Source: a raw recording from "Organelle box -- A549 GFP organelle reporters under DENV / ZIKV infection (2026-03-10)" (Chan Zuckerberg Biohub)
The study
Live human lung adenocarcinoma A549 cells, each well carrying one GFP-tagged organelle marker, were imaged in 3D every 6 h on a spinning-disk confocal in two uninfected wells, one Dengue-virus well and one Zika-virus well. The collection allows organelle and cell appearance to be compared between infected and uninfected cells over time.

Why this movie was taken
It is one of 31 uninfected control fields with this marker (wells A3 and B3); this one is from well B3. Left: GFP-tagged ACTB, a marker for the actin cytoskeleton, as the archive's maximum projection, which may not span the whole cell depth. Right: label-free phase of the same field, one plane. There are only 4 frames, at 0, 6, 12 and 18 h after the first; 0.353 µm per pixel. Fluorescence is reduced in size and shown at fixed contrast with gamma 0.7; the brightest parts can saturate. Bleaching, drift and focus are not corrected. Cells can move, divide or detach unseen between frames, and fields of one well may overlap. The field was not chosen for what it shows and may be uneventful.

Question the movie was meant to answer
How do the GFP-ACTB signal, cell shape and cell arrangement compare across 18 h without virus?

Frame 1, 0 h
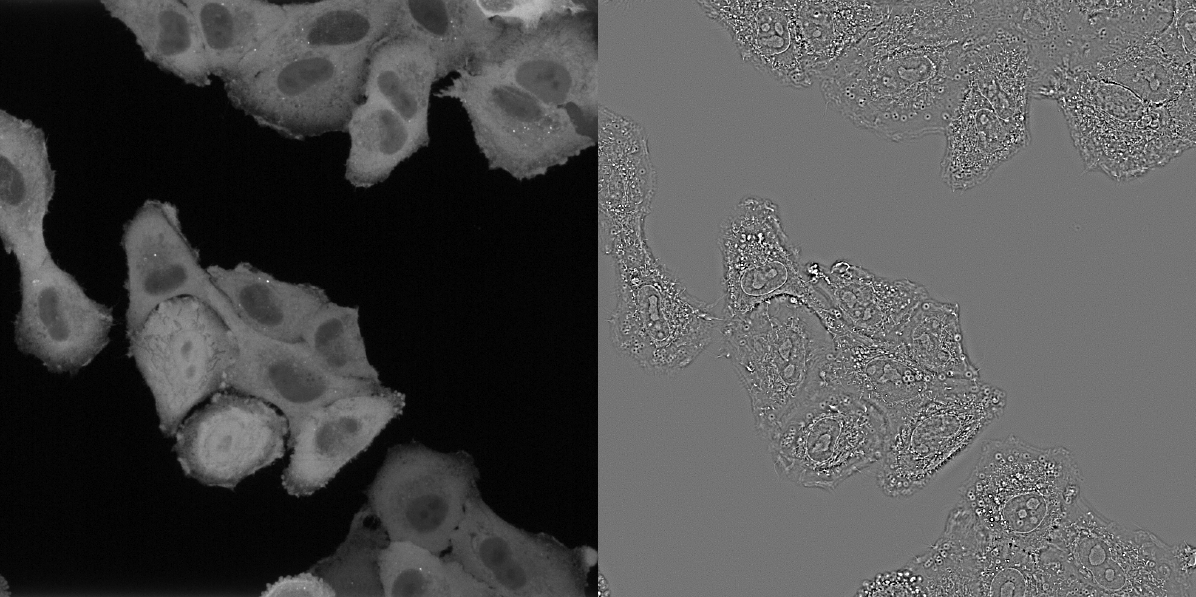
These are A549 lung epithelial cells, which build and dismantle their actin cytoskeleton continuously. Actin monomers (G-actin) join filaments that push out lamellipodia, support the cortex and cell-cell contacts, and generate tension with myosin; GFP-ACTB reports both monomer and filament. Without virus, the four time points should show how much shape, arrangement and actin signal vary on their own, the baseline for judging Dengue or Zika effects.

At 0 h the cells are subconfluent, spread in cohesive islands with open substrate between them. Most GFP-ACTB fills the cytoplasm diffusely, probably a large monomer pool plus fine meshwork, while brighter ruffles and small spikes line free edges, where filaments concentrate. Stress fibres are not evident, though the projection may miss the basal layer. Most nuclei are dim, as expected if actin is kept low there by nuclear export.

Two neighbouring cells in the central island differ: their nuclei are about as bright as the cytoplasm, and only nucleoli and thread-like organelles, probably mitochondria, exclude the signal. That suggests a freely diffusing pool, perhaps cleaved or mis-tagged GFP, or altered nuclear actin transport; the frame cannot distinguish these. Brightness also varies between cells, probably reflecting expression and thickness. No cell is clearly in mitosis.

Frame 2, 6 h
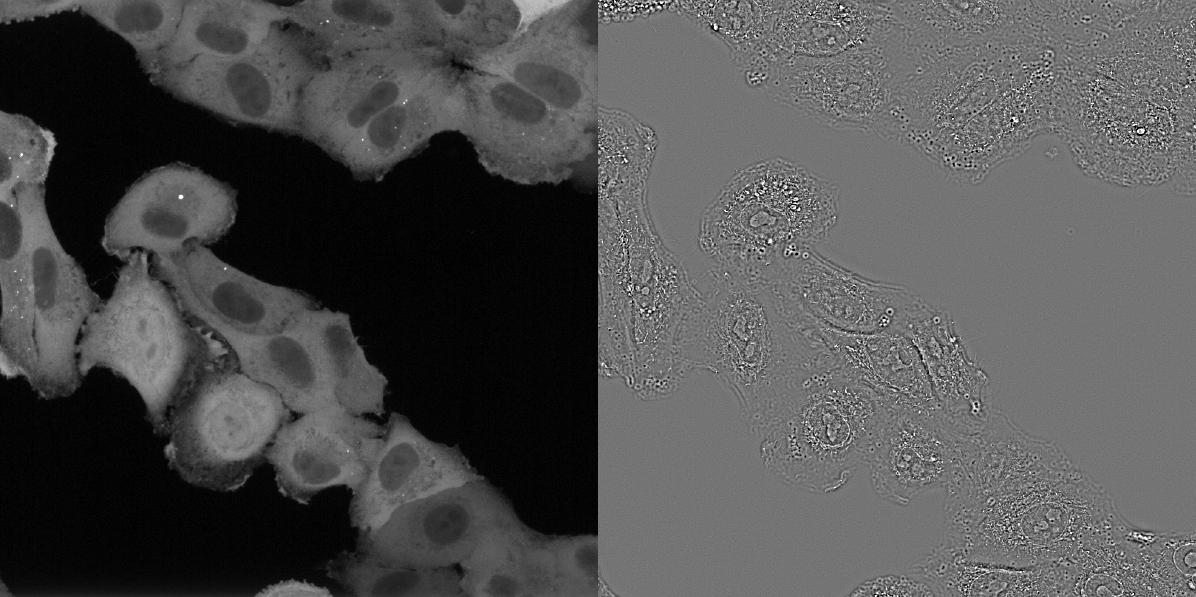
The islands are migrating and knitting together: the central one now meets cells on both flanks, and the gap in the upper sheet has closed. Actin polymerization probably advances the edges while actomyosin and adhesion turnover let the bodies follow, but six-hourly frames cannot show the paths. The apical cell of the central island has turned from a wedge into a broad fan with a ruffled edge, keeping only a narrow connection to its neighbours, as if crawling outward.

One of the two bright-nucleus cells has become angular and touches the left-hand cells through short fingers with gaps between them. This could be a young junction or one under tension. Both cells keep their bright nuclei, so this is a lasting trait of these cells, not a momentary state.

The fan cell's cytoplasmic punctum is larger and brighter, possibly an actin aggregate or a lysosomal deposit; focus may contribute. No cell is visibly in mitosis.

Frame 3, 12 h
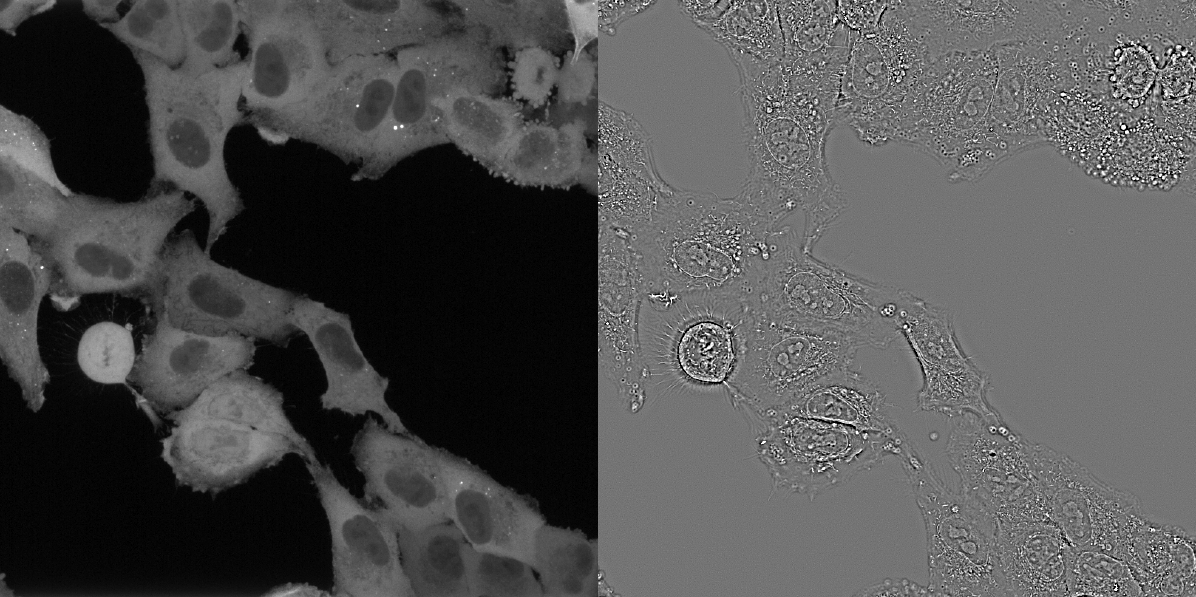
The cells are proliferating while they migrate, and two divisions are caught at different stages. One cell has rounded into a smooth, bright ball about 20 µm across, and its condensed chromosomes exclude GFP-ACTB as a dark central bar, consistent with a metaphase plate seen edge-on. Contraction of the actomyosin cortex and osmotic pressure probably drive the rounding, as in other epithelial cells (PMC4696517). Thin retraction fibres still anchor it to its former footprint and could guide respreading. Its extra brightness is partly thickness.

In the upper sheet, two rounded, bleb-covered cells are joined by a narrow neck, as expected in late cytokinesis, after a contractile ring has pinched the mother in two. The blebs suggest high cortical tension.

Beside the metaphase cell, two closely apposed bright-nucleus cells lie near where one did, probably daughters of a division missed between frames. The metaphase cell is probably the other, angular one, though nuclear envelope breakdown erases that nuclear signature. If so, the bright nucleus is inherited, favouring a stable lineage trait.

A tapering cell now bridges the upper sheet and central island, but whether it came down from the sheet or is the former fan cell moving up is unclear. The island's lower link has thinned into strands, so contacts are remodelled, not simply accumulated.

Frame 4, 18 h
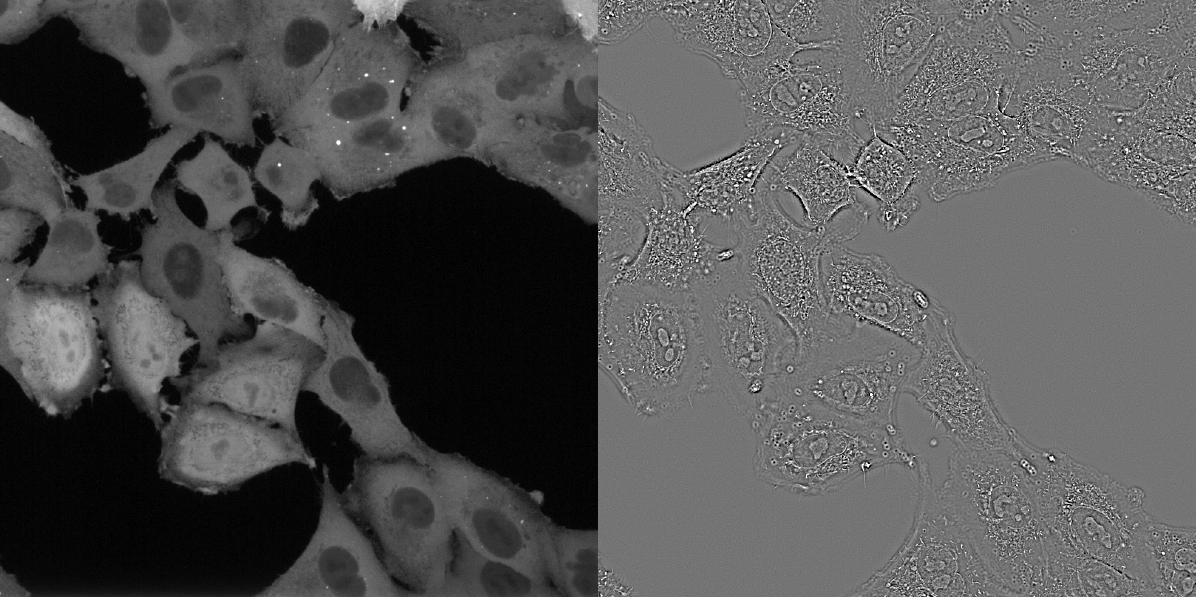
Both divisions seen at 12 h have apparently finished. Where the metaphase cell stood, two flattened cells now lie side by side, with dark nucleoli, excluded thread-like organelles and GFP-filled nuclei at least as bright as their cytoplasm; in most neighbours the nucleus is only about half to two-thirds as bright. With the earlier bright-nucleus pair still beside them, there are now four such cells, up from two at the start. This strongly supports the 12 h guess that the metaphase cell belonged to this lineage: the trait reappears after the nuclear envelope re-forms, so it is probably inherited, though its cause remains unknown. Re-adhesion and protrusion probably drove the respreading, and small gaps crossed by fine fibres separate the daughters from neighbours.

The rounded cytokinesis pair in the upper sheet is gone and flat cells occupy its place; its daughters have probably respread too, but cannot be picked out.

Between the upper sheet and central island, several small, angular cells now fill the area, probably including progeny of unseen divisions as well as migrants. Concave edges and thin tethers suggest contractile tension across few contacts. Cells now cover about 60% of the field, up from about 45% at 0 h, yet open substrate persists.

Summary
A549 cells continually assemble and dismantle actin: polymerization pushes edges forward, while myosin contraction and adhesion turnover move cell bodies and remodel contacts. At 0 h, the cells form separate islands with mostly diffuse GFP-ACTB and brighter ruffles and spikes at some free edges. By 6 h, the islands have met; one cell has changed from a wedge to a ruffled fan, and one of two bright-nucleus cells has become angular and touches the left-hand cells. At 12 h, two divisions are visible: one cell is rounded with a dark bar consistent with a metaphase plate, retraction fibres still holding its footprint, and in the upper sheet two rounded, blebbing cells are joined by a narrow neck, as in late cytokinesis. A bright-nucleus pair beside the metaphase cell probably came from an unseen division. By 18 h, two spread bright-nucleus cells occupy the metaphase site, probably its daughters, making four such cells, and the cytokinesis pair is no longer rounded or recognisable. Small angular cells now occupy the space between the upper sheet and central island, linked by tethers. Polymerization and contractility are inferred from shape; neither was measured.

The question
The movie answers this partly. Cell shape and arrangement change clearly: separate islands at 0 h have joined by 6 h, then are remodelled through thin extensions at 12 h and crowded angular cells at 18 h. Cell cover rises from about 45% to 60% of the field, through division, spreading and cells crossing the field edge in unknown shares. The GFP-ACTB pattern is broadly stable: diffuse cytoplasm, modest edge enrichment and mostly dim nuclei, about half as bright as the cytoplasm, in all four frames; the exceptional bright nuclei persist except during mitosis. Overall intensity cannot be compared reliably, because thickness, focus, bleaching and changing cell membership contribute. One field without an infected comparison shows how variable controls can be, not what virus changes.

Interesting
Bright nuclei appear heritable: two such cells at 0 h become four by 18 h, with the metaphase cell linking one probable pair. Division alone does not explain them: in another uninfected field of this well, the four cells that replace a metaphase cell and a cytokinesis pair within 6 h have dim nuclei. Cleaved GFP or altered actin import or export could explain the trait; in HeLa cells, loss of RASSF1A impairs actin export and raises nuclear actin (PMC6694222). Inheritance is likely, the cause unknown. Frequent imaging would confirm lineage; isolating a clone for GFP/actin blots, photobleaching recovery and phalloidin staining would test the cause.

Two nuclei in the upper sheet appear to stay side by side from 0 to 18 h inside what looks like one GFP-filled cell. Phase shows a line between them at 0, 6 and 12 h, and at 12 h it runs past the nuclei as a cell border would. Two tightly joined cells, perhaps sisters, are therefore likelier than one binucleate cell; confidence is moderate. A membrane and DNA stain would decide.

Bright cytoplasmic puncta are conspicuous in the fan cell at 6 h and in the upper sheet at 18 h. They could be actin aggregates, endosomal actin or lysosomal deposits; confidence in their identity is low. Phalloidin and LAMP1 co-staining, with untagged controls for autofluorescence, would distinguish these.

